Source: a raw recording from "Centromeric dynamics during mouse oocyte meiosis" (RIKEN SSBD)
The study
The collection holds confocal time-lapses of mouse oocytes on SUMO, PIAS ligases (SUMO ligases), Sgo2 and PP2A at centromeres, and on centromeric cohesion.

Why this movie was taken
It is one of several recordings of oocytes expressing PIAS1(dn), the dominant-negative C350S form of the SUMO ligase PIAS1. Similar movies show oocytes expressing mNeonGreen-CENP-C; they may be the comparison, but the record does not say so. Green is mNeonGreen-PIAS1(dn); magenta is H2B-mCherry (chromosomes). There is one fluorescence panel, a maximum projection of 10 planes 2.7 µm apart, so depth is lost and anything outside the stack is missed. 45 frames, about 20.1 min apart, from 0 to 882.5 min; 0.068 µm per pixel, a 30 µm field, smaller than a whole oocyte. The meiotic stage at the first frame is not recorded. Jumps of the whole field are probably the microscope re-centring on the chromosomes. Images are smoothed, with gamma 0.8 and one fixed contrast per channel for this movie alone, so brightness cannot be compared between movies; bleaching is uncorrected.

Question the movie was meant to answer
In an oocyte expressing PIAS1(dn), how do the chromosomes behave over the recording, and where is the fusion protein seen?

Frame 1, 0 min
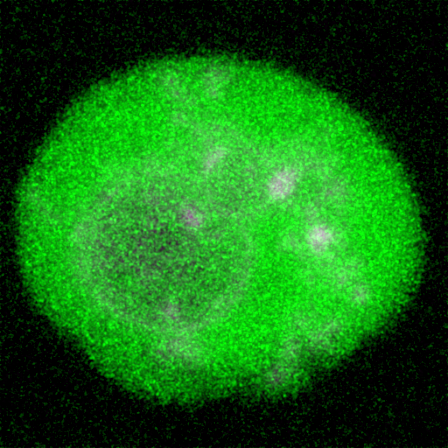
This is a fully grown mouse oocyte in prophase I, and the bright body is its nucleus, the germinal vesicle; whether it has already been released from prophase arrest cannot be told from one frame. At roughly 27 by 23 µm it is far smaller than a whole oocyte (about 75–80 µm), so the dark surroundings are cytoplasm. mNeonGreen-PIAS1(dn) fills the nucleoplasm and is scarce outside it, which indicates nuclear import and an intact envelope. The protein is weaker in a sphere about 11 µm across, the main nucleolus. H2B-mCherry marks a faint rim around that sphere, a smaller ring about 4 µm across beside it that is probably a second nucleolus, scattered patches and a few compact foci, probably condensed bivalents or pericentromeric heterochromatin. The perinucleolar rim resembles the "surrounded nucleolus" state of meiotically competent oocytes. PIAS1(dn) shows no clear centromere-like foci of its own; the pale spots are mostly added histone signal.

Normally, Cdk1 activation breaks down the envelope, the bivalents condense and congress on a spindle, and anaphase I separates homologues while Sgo2–PP2A shields centromeric cohesin. PIAS ligases promote transfer of SUMO from the E2, Ubc9, to substrates. The C350S mutant should lack this activity and probably competes with endogenous PIAS. The movie asks whether the chromosomes can still complete these steps, and where the mutant protein goes.

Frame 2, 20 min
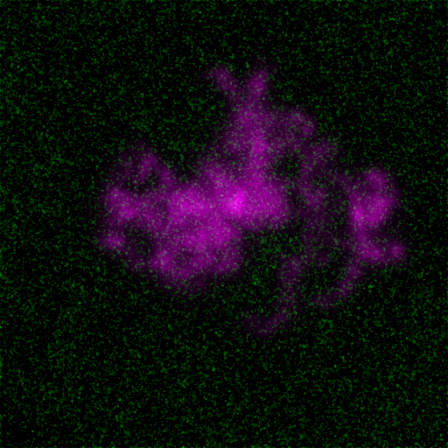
The oocyte has undergone germinal vesicle breakdown, so it is now in prometaphase I. PIAS1(dn) no longer fills a nucleus: only a weak haze remains, slightly above the earlier cytoplasmic level, as expected if the protein escaped through the opened envelope. Spreading from the germinal vesicle through the whole oocyte would dilute it roughly 30-fold, enough to explain the loss without degradation, though degradation cannot be excluded. No centromere-like foci or clear chromosomal enrichment of PIAS1(dn) remain.

The nucleolar sphere is gone too, and H2B-mCherry now marks thick, looping strands gathered over about 20 by 18 µm, brighter than before. This fits Cdk1-driven condensation of bivalents, although better centring of the stack may contribute. They are clumped and not yet individually resolved. PIAS1(dn) therefore has not blocked entry into meiosis I. Breakdown within 20 min of the first frame means that release from prophase arrest had probably already begun when recording started.

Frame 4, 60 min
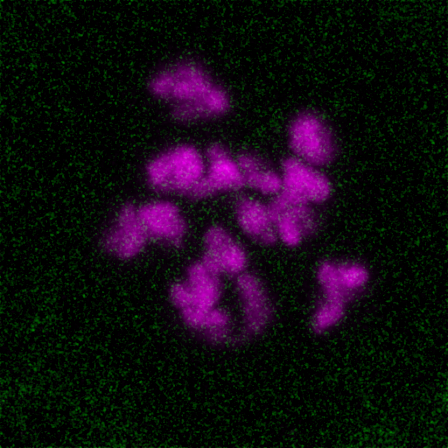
The oocyte is now in early prometaphase I, and its chromatin has resolved into separate bivalents. H2B-mCherry forms thick, partly joined rods by 40 min and short, compact bodies by 60 min, still spread over about 18 by 19 µm. Compaction therefore happens within each chromosome rather than by drawing the whole group together. A Y-shaped bivalent at the edge of the group appears to shorten from about 7 to 5 µm, though tilting could contribute. Condensin and topoisomerase II normally drive this shortening and untangling. I count roughly a dozen bodies, fewer than the expected 20 bivalents, because some overlap in projection or lie outside the stack.

The bivalents have also changed position, probably pushed by microtubules growing among them, but the spindle is unlabelled and no metaphase plate has formed. PIAS1(dn) remains a weak cytoplasmic haze, without clear centromeric foci or chromosomal enrichment. Its expression has not prevented bivalent condensation or individualisation.

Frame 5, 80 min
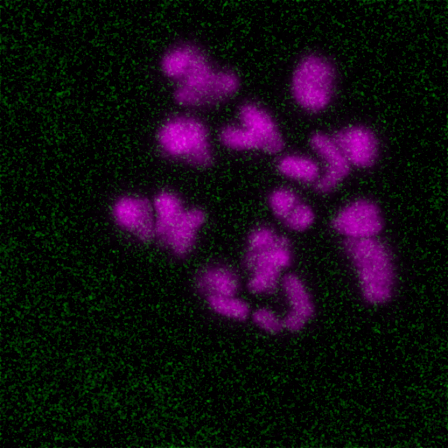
The bivalents are spreading apart in prometaphase I, and several that were merged at 60 min now stand clear of their neighbours. The count rises to about 16–18 bodies, closer to the expected 20. The group widens only slightly, to about 19 by 19.5 µm, so most of the change is rearrangement within it. Bivalents on opposite sides shift by different amounts, and an oval one at the margin moves outward by roughly 3–4 µm, so this is not just drift of the whole field.

A chromatin-poor gap has opened near the middle of the group. In normal mouse oocytes, a growing ball of microtubules pushes bivalents outward before they form a belt around the spindle. That is probably happening here, though microtubules are unlabelled and projection could exaggerate the gap. One body has two clear lobes about 4 µm end to end, consistent with paired homologues. No plate has formed. PIAS1(dn) remains diffuse, without centromeric foci, and has not prevented this dispersal.

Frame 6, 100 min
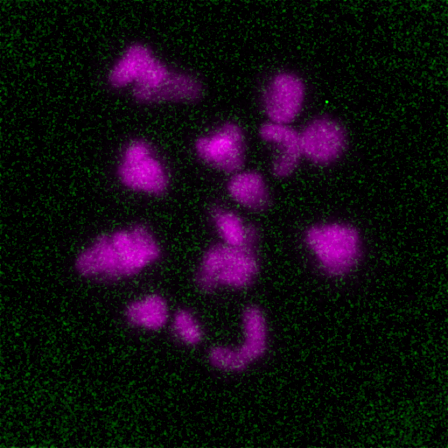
The oocyte is still in prometaphase I, and its bivalents keep dispersing and turning without lining up. The whole group shifts by about 3 µm, which is probably drift or re-centring. Beyond that shift, the bivalents at opposite ends move about 2–3 µm farther apart, lengthening the group from about 19 to 22 µm while its width hardly changes. This fits a growing microtubule mass pushing them outward, or chromosome arms being carried by motors, though the spindle is unlabelled.

Countable bodies fall to roughly 13–14 because neighbours now overlap: two at one flank and two at the opposite flank have each become a single broad mass. Rotation or movement in depth explains this better than fusion. A file of bivalents between two chromatin-poor spaces qualifies the single central gap noted at 80 min; they may sit above or below a ball of microtubules.

There is no plate and no clear homologue separation. PIAS1(dn) remains diffuse, without centromeric foci.

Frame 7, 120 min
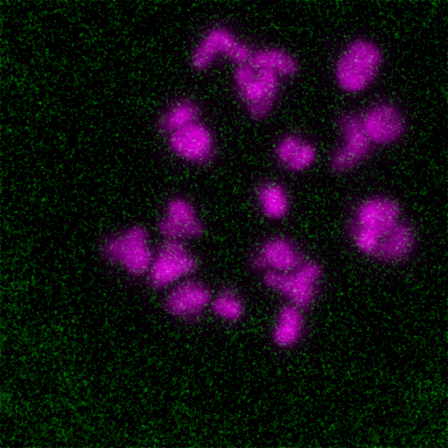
The oocyte remains in prometaphase I, with bivalents still being rearranged rather than collected into a plate. Beyond a whole-group shift of about 3–4 µm, the group widens from about 19 to 21 µm while its length stays near 22 µm. Pushing by an enlarging microtubule mass would fit, though the spindle is unlabelled.

The broad flank mass from 100 min now resolves into at least two bivalents, supporting overlap rather than fusion. Counts rise to about 18–20, close to the expected 20. The J-shaped body at the group's end is replaced by shorter forms, probably through turning or tilting, though I cannot trace it with certainty. One inner body shows two touching lobes, consistent with homologues still paired.

A file of bivalents still runs between the two chromatin-poor spaces, so there is no clear ring in this view. PIAS1(dn) shows no centromeric foci; its haze looks slightly weaker among the bivalents than in surrounding cytoplasm, but the signal is near noise.

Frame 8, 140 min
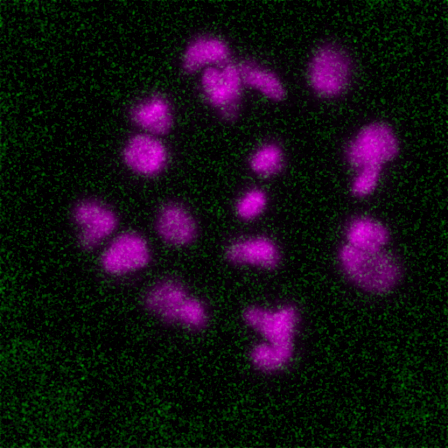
The oocyte is still in prometaphase I, and its outer bivalents are moving farther from the centre while several inner ones stay behind. After allowing for a whole-group shift of about 2 µm, bivalents on three sides have moved outward by roughly 1–2 µm, and the group now spans about 22 by 22.5 µm. The motion is not uniform, since one inner bivalent has moved about 1.5 µm toward the centre. An outward push from a growing microtubule mass fits, with the file of inner bivalents probably lying above or below it, although the spindle is unlabelled.

Two overlapping neighbours at one flank now stand apart. Each is about as large as a whole bivalent, so this is unlikely to be homologues separating. The two-lobed inner body has become a single oval, probably by turning. Around 18–20 bodies are countable, and there is no plate.

PIAS1(dn) remains a near-noise haze without centromeric foci, again patchily stronger in cytoplasm away from the bivalents.

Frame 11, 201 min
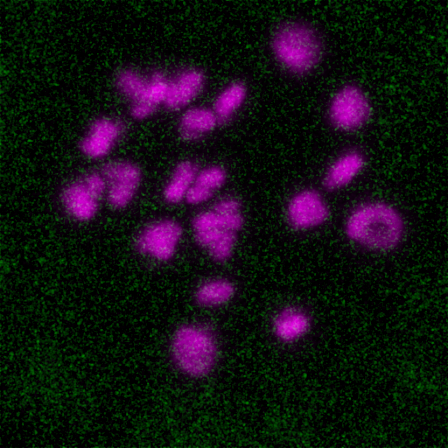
The oocyte is still in prometaphase I. Its bivalents formed a fairly clear ring of about 20 µm or more by 160–181 min, with three or four left inside it, but by 201 min that order has loosened. Beyond a whole-group shift of several micrometres, perhaps with slight rotation, some bivalents on one flank have moved inward by about 2–3 µm, while a chromatin-poor space persists between the inner bivalents and the opposite flank.

The ring, which qualifies the 120-min note, fits a prometaphase belt seen roughly end-on, or bivalents on the surface of a microtubule ball. Kinetochore capture or spindle reorganisation probably moves them inward, though depth is lost and microtubules are unlabelled.

One outer bivalent, about 3.8 by 3.3 µm, has a central hole, clear since 181 min, as expected when chiasmata and cohesion join homologues near both ends. About 19–20 bodies are countable, with neither plate nor segregation. PIAS1(dn) remains a near-noise haze without centromeric foci.

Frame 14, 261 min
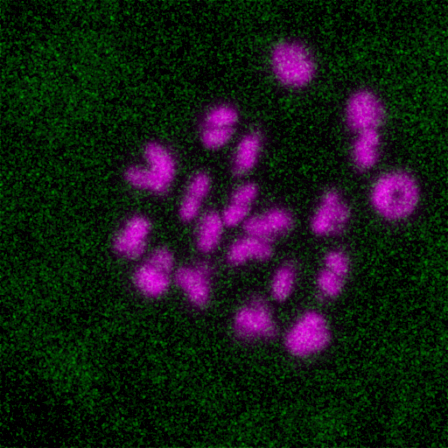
The oocyte is probably still in prometaphase I, reshuffling its bivalents into a slightly tighter group. The group spans about 21 by 21.5 µm, down from roughly 23 by 24 µm. The contraction was uneven: bivalents crowded onto one flank at 221 min, then spread apart again. Five or six now lie inside the group, against three or four in the earlier ring, so some have probably moved inward, though depth is lost.

I count about 20 bodies, taking one V-shaped form as a single bivalent. This matches the expected number and argues against early homologue separation. Several are rods about 3 µm long with a central waist, as expected of joined homologues. Many inner rods lie roughly parallel, perhaps pulled along a developing spindle axis, but others lie across them, so bipolar attachment is unproven. The hole-bearing bivalent keeps its closed ring.

In other mouse oocytes congression takes about 4 h (PMC6680117), and a plate viewed down the spindle axis would look like a rounded field of bivalents, so the lack of a visible band is not evidence of a PIAS1(dn) defect. The cytoplasmic haze of mutant protein has begun to brighten since about 221 min, probably through continued synthesis; it stays weaker among the bivalents and forms no centromeric foci.

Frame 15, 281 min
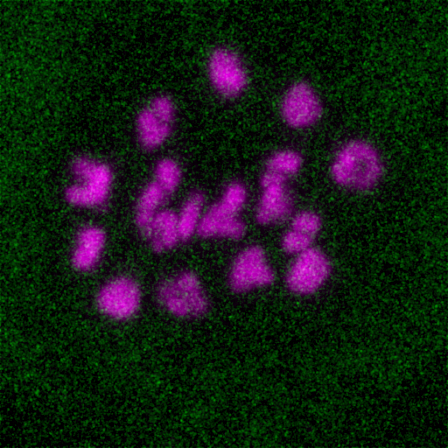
The oocyte is still in prometaphase I, and part of its bivalent population is now gathering toward the middle. The group moves as a whole by about 3 µm and turns by roughly 10–15°, perhaps from spindle or oocyte rotation. Beyond that, bivalents on one flank move inward by about 3 µm, so the group shortens from about 21 to 18 µm while its width stays near 21 µm. Several inner bivalents now form a crowded, uneven band. Early congression by motors and kinetochore microtubules is a plausible cause, but tilting of the whole group could also flatten the projection, and many bivalents remain peripheral.

Two bivalents touching end to end at 261 min probably now stand apart. Each was bivalent-sized and the count remains about 19, so this is not evidence of homologue separation. The ring bivalent's hole is less distinct, probably from tilting.

PIAS1(dn) stays diffuse and weaker among the bivalents, without centromeric foci.

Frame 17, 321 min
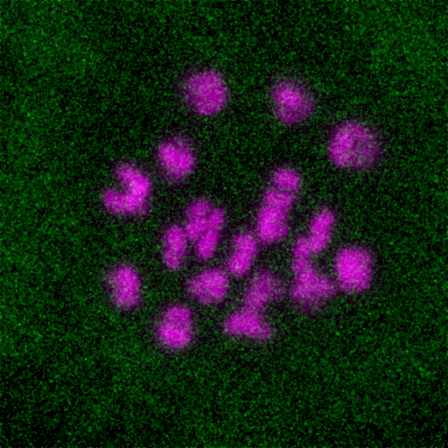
The oocyte is in prometaphase I or nearing metaphase I, and its bivalents still show no plate in this view. The crowded inner band of 281 min loosens by 301 min into separate rods and stays loose at 321 min, so overlap or tilting probably explained much of that crowding.

The whole group turns by roughly 15°, continuing in the same sense as at 281 min. Five or six inner rods, each about 3 µm long, stay roughly parallel, which suggests they are held in a common structure, probably the unlabelled spindle. Their alignment would fit kinetochores being pulled toward opposite poles, but tension is not shown. Between 301 and 321 min the group also narrows from about 21 to 19 µm, while many rounded bivalents stay peripheral. Rounded bivalents around short inner rods could also be a plate seen almost down the spindle axis: in a CENP-C oocyte filmed the same day, a group that was band-like by about 200 min looked similarly rounded and scattered once it faced the viewer at 381 min. Lost depth leaves both readings open.

About 20 bodies are countable, so there is no sign of homologue separation. The ring bivalent's hole reappears at 301 min and fades again, supporting tilting. PIAS1(dn) keeps brightening in the cytoplasm, remains weaker around the bivalents, and forms no centromeric foci.

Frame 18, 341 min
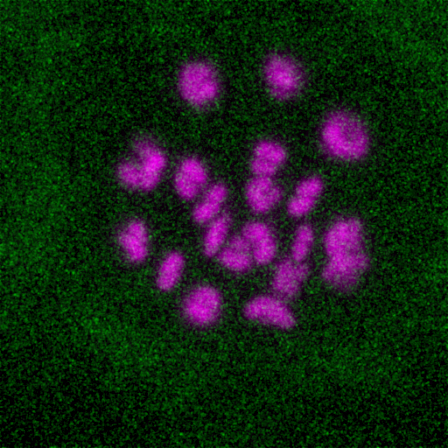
The oocyte is still in prometaphase I, and bivalents on one side are being drawn toward the rest. Most of the group shifts about 1 µm, but the V-shaped bivalent and three or so neighbours on its flank move roughly 1.5–3 µm inward relative to the three bivalents at the far end, assuming I have matched them correctly. The group narrows from about 18.5 to 17 µm while its length stays near 18.5 µm. Kinetochore capture and motor transport could do this, although tilting could contribute. The three far-end bivalents, including the ring-shaped one, barely change their spacing, so congression is at best partial.

The turning of 321 min does not clearly continue. At least five rods keep a similar slant, which supports their being held on a shared spindle axis. A joined file now shows two bodies meeting end to end, while two bivalents probably overlap on the opposite flank. The count stays near 20, without homologue separation or a plate. PIAS1(dn) remains diffuse, without centromeric foci.

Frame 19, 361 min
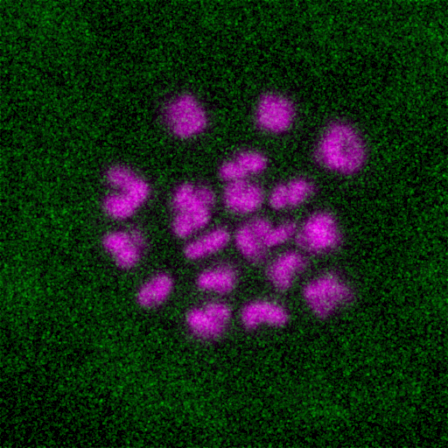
The oocyte remains in prometaphase I, and its bivalents now reorient together. At least four inner rods, plus one at the margin, swing by roughly 25–35° in the same sense, assuming I have matched them correctly, yet the outer bivalents do not circle the group that way. This supports a shared axis, probably the unlabelled spindle, but not simple in-plane rotation of the whole assembly. A spindle tilting in depth, or re-forming attachments, could do this.

Two of the three far-end bivalents also come about 1.5–2 µm closer to the opposite end, shortening the group from about 18.5 to 16.5–17 µm while its width stays at 17–18 µm. This fits partial congression, though tilt could contribute.

The overlapping flank pair now stands apart as two bivalent-sized bodies, while another pair overlaps on the opposite side. About 20 bodies still argue against homologue separation. No plate has formed, and PIAS1(dn) remains a weak haze without centromeric foci.

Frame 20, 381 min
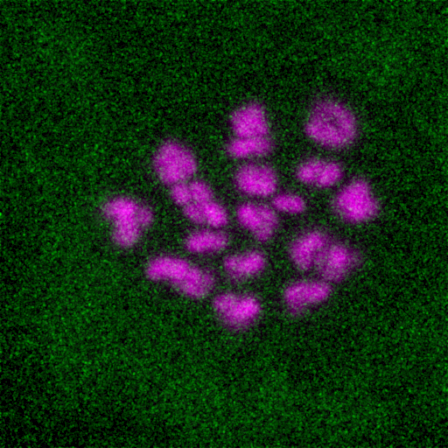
The oocyte is in late prometaphase I, or in metaphase I seen nearly down the spindle axis, and its bivalents keep circling and turning. After allowing for a whole-group shift of under 1.5 µm, bivalents on most sides travel around the group in one sense, by roughly 10–20°. The inner rods turn the opposite way, by about 20–45°, and so carry on the swing seen at 361 min rather than reversing it. Opposed motions rule out rigid in-plane rotation. If the bivalents lie nearly along the line of sight, a small change in the direction in which the spindle leans would swing their projected axes widely; changing kinetochore attachments are an alternative, and microtubules are unlabelled.

One far-end bivalent moves inward by about 3 µm, and two flank neighbours now overlap as one curved body, while the V-shaped and ring-shaped bivalents stay peripheral. The group keeps tightening, which fits continuing congression, tilt or both.

A small body previously touching its neighbours now stands apart, but the count remains about 20, so homologues have not visibly separated. PIAS1(dn) stays diffuse, weaker around the bivalents and without centromeric foci.

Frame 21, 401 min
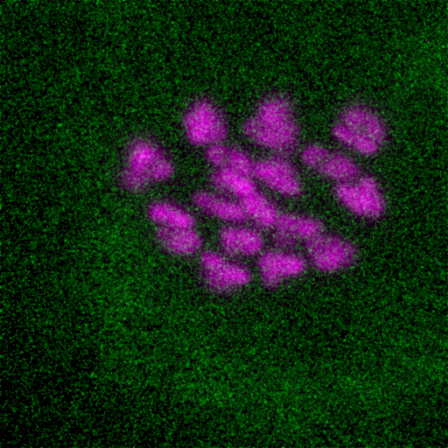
The oocyte is in late prometaphase I, or in metaphase I seen obliquely, and its bivalents now turn together more coherently. After a whole-group shift of about 1.5 µm, the outer bivalents reverse their 381-min motion and travel back around the group by roughly 15–20°. The inner rods carry on in the sense they have followed since 361 min, by a further 15–30°, so outer and inner bivalents now turn the same way. Rotation of a shared spindle could carry both, with tilt in depth or changing attachments probably contributing.

Several inner rods are also slimmer and longer, about 3.5–3.8 µm against 3 µm. Kinetochores pulling homologues toward opposite poles could stretch them, though tilting into view would look similar. The group shortens from about 15.5 to 13.5 µm as opposite flanks draw closer, fitting partial congression or tilt. The crowded inner rods run nearly end to end in a diagonal file, unlike a metaphase plate seen from the side, and the V- and ring-shaped bivalents remain peripheral.

About 18–20 bodies show no clear homologue separation. PIAS1(dn) remains diffuse, without centromeric foci.

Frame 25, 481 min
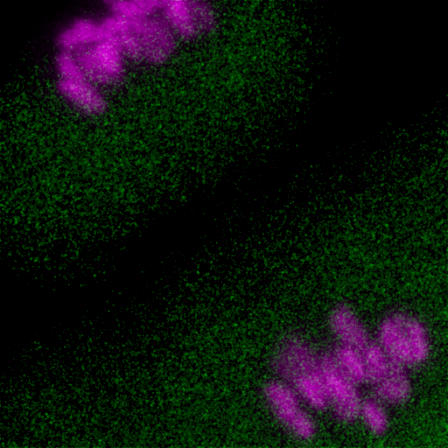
The oocyte has completed anaphase I and is dividing: two chromosome sets now lie about 27 µm apart, with a dark, PIAS1(dn)-free cleft between them that is probably the cytokinetic furrow. At 421–441 min slender bivalents lined up increasingly in parallel, their shared axis still swinging in the one sense kept since 361 min, and by 461 min all had gathered into a band about 15 by 8 µm, the first clear plate. Congression probably combined with the spindle tilting into side view, so the "no plate" of recent notes may partly reflect an oblique view.

The plate lay within about 10 µm of the cell edge, so one set, near a cell edge, is probably entering the polar body. Separase cleavage of arm cohesin would normally release the homologues; no lagging chromosome is visible within the stack. Whether sister centromeres stay joined cannot be resolved, and one set is cut off.

Division roughly 7.5 h after envelope breakdown fits the roughly 4 h of congression and 4 h of metaphase reported for mouse meiosis I (PMC6680117), so in this oocyte PIAS1(dn) blocks neither congression nor homologue separation. The weaker zone around the bivalents had faded by 461 min. The protein is diffuse in both compartments, without centromeric foci.

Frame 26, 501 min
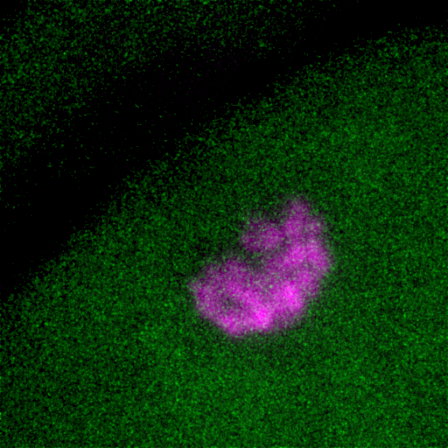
The oocyte is in telophase I and completing cytokinesis, and the chromosome set it probably retains has gathered into one compact mass. At 481 min this set was a spread of separate rods about 11 by 9 µm. It is now a brighter crescent of about 10 by 6.5 µm in which individual chromosomes cannot be counted. Shortening spindle fibres probably pack them together, with better centring adding brightness. The crescent opens toward the cleft, perhaps around remaining midzone microtubules or with outer chromosomes trailing, though both are unlabelled guesses.

The cleft now runs unbroken across the field, where faint signal spanned its middle at 481 min, so the furrow has probably ingressed further; a thin midbody bridge would be invisible. The polar-body set is now outside the re-centred field.

PIAS1(dn) is brighter in the oocyte cytoplasm, extending a rise that began in prometaphase I, so continued synthesis is more likely than a better-placed stack alone. It has no chromosomal enrichment or centromeric foci, and does not accumulate as in a nucleus, as expected when mouse oocytes pass directly toward meiosis II.

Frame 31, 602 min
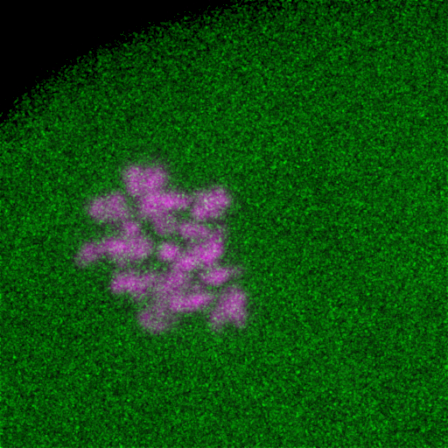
The oocyte has passed from telophase I into what is probably prometaphase II. Its retained chromosomes stay in a crescent at 521 min, flatten into a band about 13 µm long by 542 min, then open into separate rods spread over about 16 by 10 µm at 562 min. They draw together by 582 min and now lie loosely within about 11.5 by 11.5 µm, without a clear plate. Disassembly of the anaphase spindle and growth of a second one, with chromosomes recaptured, probably drives this; microtubules are unlabelled. The chromosomes come apart about 80–100 min after anaphase began, matching the roughly 80 min reported for anaphase plus a brief, partly decondensed interkinesis in other mouse oocytes (PMC6680117).

No PIAS1(dn)-filled nucleus forms, as expected when Cdk1 activity recovers quickly. I count roughly 15–18 bodies. Several are two-lobed, consistent with joined sisters, so wholesale sister separation is unlikely, though overlap could hide a few single chromatids.

Across the cleft, the polar-body set came into view and also loosened at 562 min. PIAS1(dn) brightens further in the oocyte, probably through synthesis, with focus perhaps contributing, and remains without centromeric foci.

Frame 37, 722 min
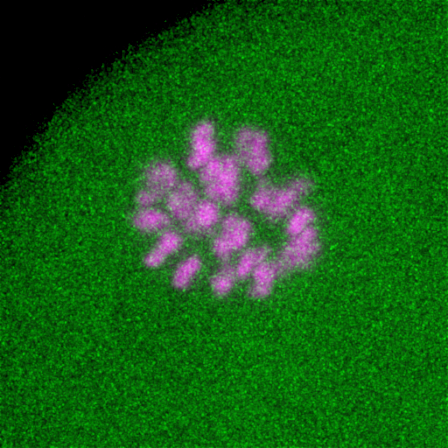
The oocyte is still in meiosis II about four hours after anaphase I, with condensed chromosomes that rearrange rather than segregate. The loose cluster opens by 642 min to about 13 by 12 µm, and its members then keep turning and changing neighbours within a group of about 12 µm. By 722 min they form a rounded rosette. In other mouse oocytes prometaphase II takes about 70 min and metaphase II is reached roughly 2.5 h after anaphase onset (PMC6680117), so a metaphase II plate seen nearly face-on is likely; without a spindle marker or depth, slow congression remains possible.

I now count about 18–20 bodies, close to the 20 sister pairs expected rather than 40 free chromatids. Cohesion has therefore probably survived at most centromeres. The view limits this: sisters lying one above the other along the line of sight would count as one body whether or not still joined, and a few small bodies could be pairs seen end-on or single chromatids. A rod over 5 µm long at 682 min is probably two chromosomes lying end to end.

The group stays several micrometres from the cortex, as expected of a meiosis II spindle. PIAS1(dn) remains diffuse in the cytoplasm, without centromeric foci.

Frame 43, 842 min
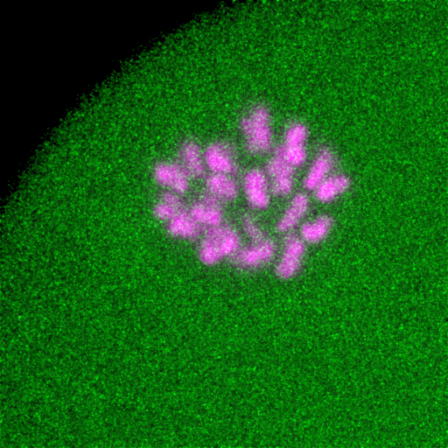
The oocyte remains in meiosis II, and about six hours after anaphase I it still holds its chromosomes without separating sisters. The group turns through several projections: members merge into broad masses around 782 min, the group narrows to an oval band about 9 µm across at 802 min, then reopens to about 13 by 12 µm. Narrowing and reopening within 40 min fits a flattened group tipping on a rocking spindle, which makes a metaphase II plate seen nearly face-on more likely now, though incomplete congression remains possible without depth or a spindle marker.

The reopened view resolves 19–20 bodies, many of them rods 2.5–3 µm long, some with a central waist. This strengthens the case that sister pairs are intact; one faint inner body could be a deeper pair or a single chromatid. Unfertilised mouse oocytes normally stay arrested here because Emi2 inhibits APC/C, so the absence of anaphase II is expected. PIAS1(dn) stays diffuse in the cytoplasm, without centromeric foci.

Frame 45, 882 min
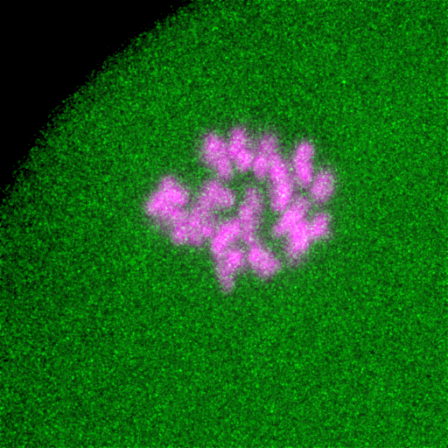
The oocyte ends the recording still in meiosis II, about 6.5–7 h after anaphase I, with condensed chromosomes that shift individually rather than separate. The group stays about 13 by 11–12 µm. Several chromosomes on one flank keep their arrangement from 862 to 882 min, while two outer ones probably move 1–2 µm inward and another turns by roughly 60°. That is at most about 0.1 µm per minute, no faster than the average chromosome speed reported for metaphase II in mouse oocytes (PMC6680117), so it fits an arrested plate with small adjustments or rocking and need not mean that attachments are failing.

I count about 19 bodies at 862 min and 17–18 at 882 min as neighbours overlap, so there is no sign of wholesale sister separation. The faint inner body can no longer be resolved, leaving a single chromatid possible.

PIAS1(dn) went from nuclear to diffuse cytoplasmic, never forming visible centromeric foci. Its expression permitted meiosis I and the transition to meiosis II in this oocyte; without centromere labels, spindle labels or a matched control, subtler attachment or cohesion defects remain untested.

